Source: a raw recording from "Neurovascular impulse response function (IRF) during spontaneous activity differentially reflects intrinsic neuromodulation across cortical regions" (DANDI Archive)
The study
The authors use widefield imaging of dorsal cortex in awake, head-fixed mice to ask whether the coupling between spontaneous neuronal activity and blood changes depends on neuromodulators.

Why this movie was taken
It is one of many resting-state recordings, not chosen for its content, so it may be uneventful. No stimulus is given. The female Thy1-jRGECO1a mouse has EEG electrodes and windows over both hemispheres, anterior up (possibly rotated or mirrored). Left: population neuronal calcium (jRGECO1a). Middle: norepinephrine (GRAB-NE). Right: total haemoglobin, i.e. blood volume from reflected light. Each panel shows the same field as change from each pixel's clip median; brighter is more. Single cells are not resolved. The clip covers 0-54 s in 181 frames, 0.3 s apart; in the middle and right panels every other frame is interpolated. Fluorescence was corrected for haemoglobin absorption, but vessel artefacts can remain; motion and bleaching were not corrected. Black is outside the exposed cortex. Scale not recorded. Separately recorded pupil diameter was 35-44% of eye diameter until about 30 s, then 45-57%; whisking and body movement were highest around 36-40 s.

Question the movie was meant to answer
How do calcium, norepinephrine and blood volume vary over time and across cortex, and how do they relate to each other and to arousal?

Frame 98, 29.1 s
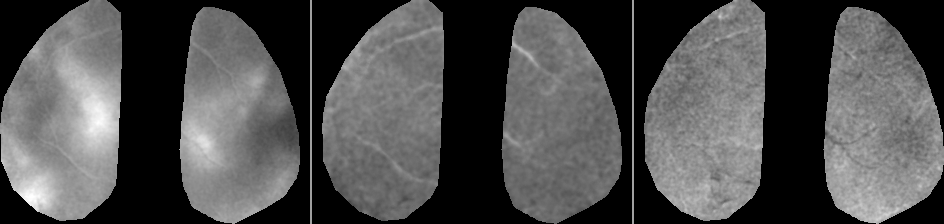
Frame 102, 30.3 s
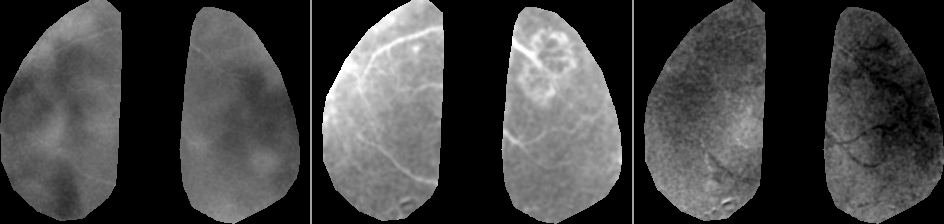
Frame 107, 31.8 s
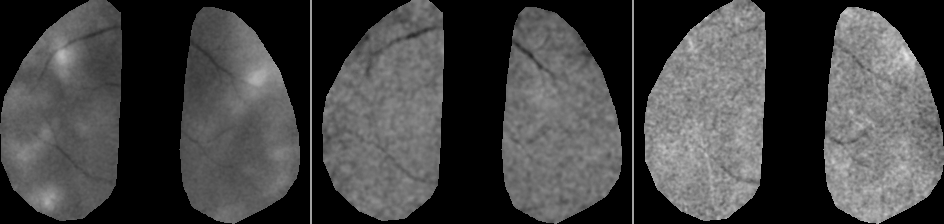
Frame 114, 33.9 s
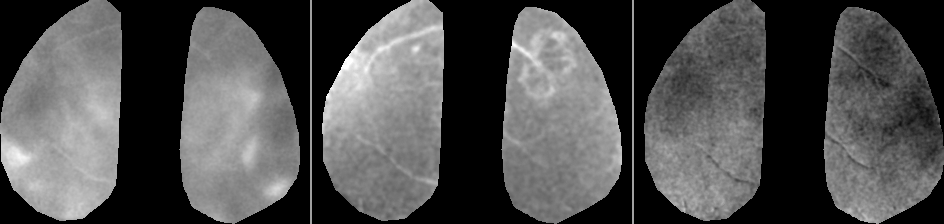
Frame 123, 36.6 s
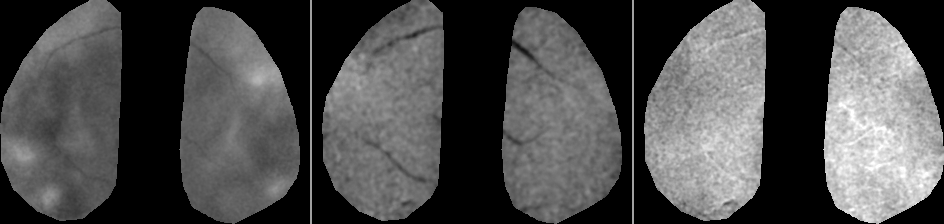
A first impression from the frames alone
Vessel lines in the norepinephrine sensor seem to follow the direction of blood-volume change, not blood content. Seen: sensor vessel lines are bright while blood drains (30.3, 38.1-39.0, 53.1 s) and dark while it refills (31.8, 36.6, 43.2-43.5 s). They are weak or absent over the lateral branches near blood-volume troughs (42.0, 54.0 s), when those branches are most empty. At 38.4 s medial branches are bright in the sensor while still holding excess blood, and at 39.0 s they are bright while empty. Simple leftover haemoglobin absorption should instead be largest at the trough and keep one sign. Inference: the residual contains a rate-of-change term. This could come from a timing offset between the fluorescence and reflectance frames used for correction, or from oxygenation changing out of phase with volume. It could also distort the lag and strength of the cortex-wide opposition between GRAB-NE and blood volume.

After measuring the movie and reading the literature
Vein lines in sensor movies track blood-volume change
In these brain movies many large surface veins brighten and darken in the norepinephrine picture partly with how fast blood volume is changing; a norepinephrine-blind sensor and the red calcium channel show the same, so it is leftover blood signal and not norepinephrine, though its exact cause (perhaps delayed vein oxygenation) could not be tested.

Blood absorbs the light that excites and leaves fluorescent sensors, so widefield movies are corrected with haemoglobin measured by reflectance. The first reader saw surface-vessel lines in the norepinephrine panel following whether blood volume rises or falls. The decisive test, raw vein fluorescence against oxy- and deoxyhaemoglobin, cannot be run here, so the cause stays untested.

What is seen: with non-interpolated frames, five hand-chosen main-movie veins depend on blood volume and also on its rate, bright while volume falls; the rate adds 0.19-0.25 to R2 and improves held-out prediction. The same masks moved into tissue give none. In an unselected test over all six movies, 20 of 28 long ridges reaching the midline edge show it, 3 of 28 show the opposite, and of long ridges elsewhere only 1 of 13 does. So it belongs to many draining veins, not to all vessels. Content matters too: upper veins stay bright at the 42 and 54 s troughs and frontal loops simply mirror blood volume. 'Direction as well as content, in veins' is the claim kept.

It repeats in the mutant sensor (6 of 8 ridges) and two other mice (3 of 5, 2 of 2). In the same mouse one clip shows it only in-sample and another mostly fails (2 of 6). The calcium panel has the same sign in 18 of 20 ridges. It is therefore not norepinephrine at vessels.

Why a rate-like term? A timing offset looks too small: a rig of this type cycles four colours in about 100 ms, and a simulated 0.1 s shift gives vein contrast 3 to 26 times below that seen, though some veins fit an offset-style model slightly better. Motion proxies explain as much as the rate in several veins but do not remove it. In 11 of 13 calcium veins brightness follows blood volume 0.5-0.9 s earlier. Late loss of deoxyhaemoglobin from veins is known (PMC5003860), so delayed oxygenation plus under-corrected volume is my best explanation, at about 50%. Venous pressure or filling (PMC11931294) and motion remain open.

The result may well be produced by the haemoglobin correction itself, since that is what it concerns; clipping is negligible and interpolation was excluded. Sampling at 0.6 s limits lag precision.

The worry about the cortex-wide opposition of GRAB and blood volume is untested: ring subtraction would hide any uniform tissue term.

The source paper could not be opened. Vessel residuals after correction and late venous washout are known from PMC5003860; what remains is the rate-like time course, shared by real, mutant and red sensors. A useful caution of a known kind.

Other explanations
1. Timing offset between fluorescence and reflectance frames as main cause: about 0.05. A rig of this type cycles four colours in typically 100 ms (PMC11177117). A simulated full 0.1 s offset (coefficient 0.84 %/uM is my estimate) gives vessel contrast SD 0.007-0.054%, 3 to 26 times below the observed rate part, 0.10-0.41%. Without ring subtraction the simulation reaches 0.05-0.25%, so it could matter for uncontrasted signals. Fits using vessel-minus-tissue HbT and its derivative beat the plain rate model in main RL (0.38 vs 0.32), o5 RU (0.23 vs 0.17), o5 RL (0.21 vs 0.20) and all o6 veins, but mostly through the volume term, and the derivative coefficient changes sign between veins, unlike an offset. Not tested on raw frames.
2. Venous volume, pressure or flow dynamics: about 0.25. Draining veins lose HbT early at locomotion onset (PMC11931294). In o3 and o4 vein HbT contrast does carry a negative rate term (R2 0.22-0.78), which neither supports a simple filling account nor excludes venous dynamics.
3. Motion or focus: about 0.15. HbT shows bright/dark edge pairs. Motion proxies (three high-pass HbT components, which may also contain vein signal) explain as much as or more than the rate in several veins (main LL 0.31 vs 0.30, o6 LU 0.68 vs 0.34). Adding the rate still raises R2 in all veins read and the coefficient stays negative (main LU 0.63->0.78), but in mutant LM only 0.48->0.56 with a smaller coefficient. Axial focus not testable.
4. Instantaneous one-sign HbT residual alone: insufficient for the main-movie veins, adequate for frontal loops and most o6 vessels.
5. Norepinephrine at vessels: about 0.02 (mutant and red channel).

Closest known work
Nearest: PMC5003860 (opened, passages): same ex-em correction, a corrected image with 'only minor vessel artefacts', average pathlength as an assumption, and late venous HbR washout. Left as new: the time course of such residuals (a rate-like term on midline-draining veins) and its presence in a mutant sensor and a red channel.
PMC11177117 (opened, passages): similar rig and correction; no time course of vein residuals in the passages read.
PMC12119086 (opened, passages): occlusion of GFP fluorescence depends on vessel size and oxygenation, mainly two-photon; no rate term in passages read.
PMC11931294 (opened, passages): early HbT fall in draining veins; reflectance only.
PMC4922613 (abstract only): local and global haemodynamics; does not treat this.

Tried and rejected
- Hand-chosen vein lists were picked after seeing maps, so they overstate consistency; the unselected test in a check gives 20 of 28.
- Free-lead single HbT predictor: GRAB lead only 0.2-0.4 s in main; a mix of content and rate.
- A check masks missed the lower veins and merged flower loops with the trunk; replaced in a check.
- Calcium numbers in checks are invalid (calcium panel displaced 10 px by padding); corrected in checks.
- Held-out gain in o5 mostly leaves R2 below zero; I no longer call it a clear repeat.
- Tissue GRAB versus HbT: near-zero-lag opposition in main (r -0.62), weaker in the mutant (-0.20); no evidence the vein rate term explains it.
- Processing: interpolated frames excluded; top clipping 0.2% of pixels or less and bottom clipping 1.3% or less, so display clipping is unlikely. Median subtraction cannot create a rate term. Sampling at 0.6 s, 54 s excerpts and smoothing limit lag precision and may distort fast HbT swings; the authors' haemoglobin correction itself may well have produced the effect.

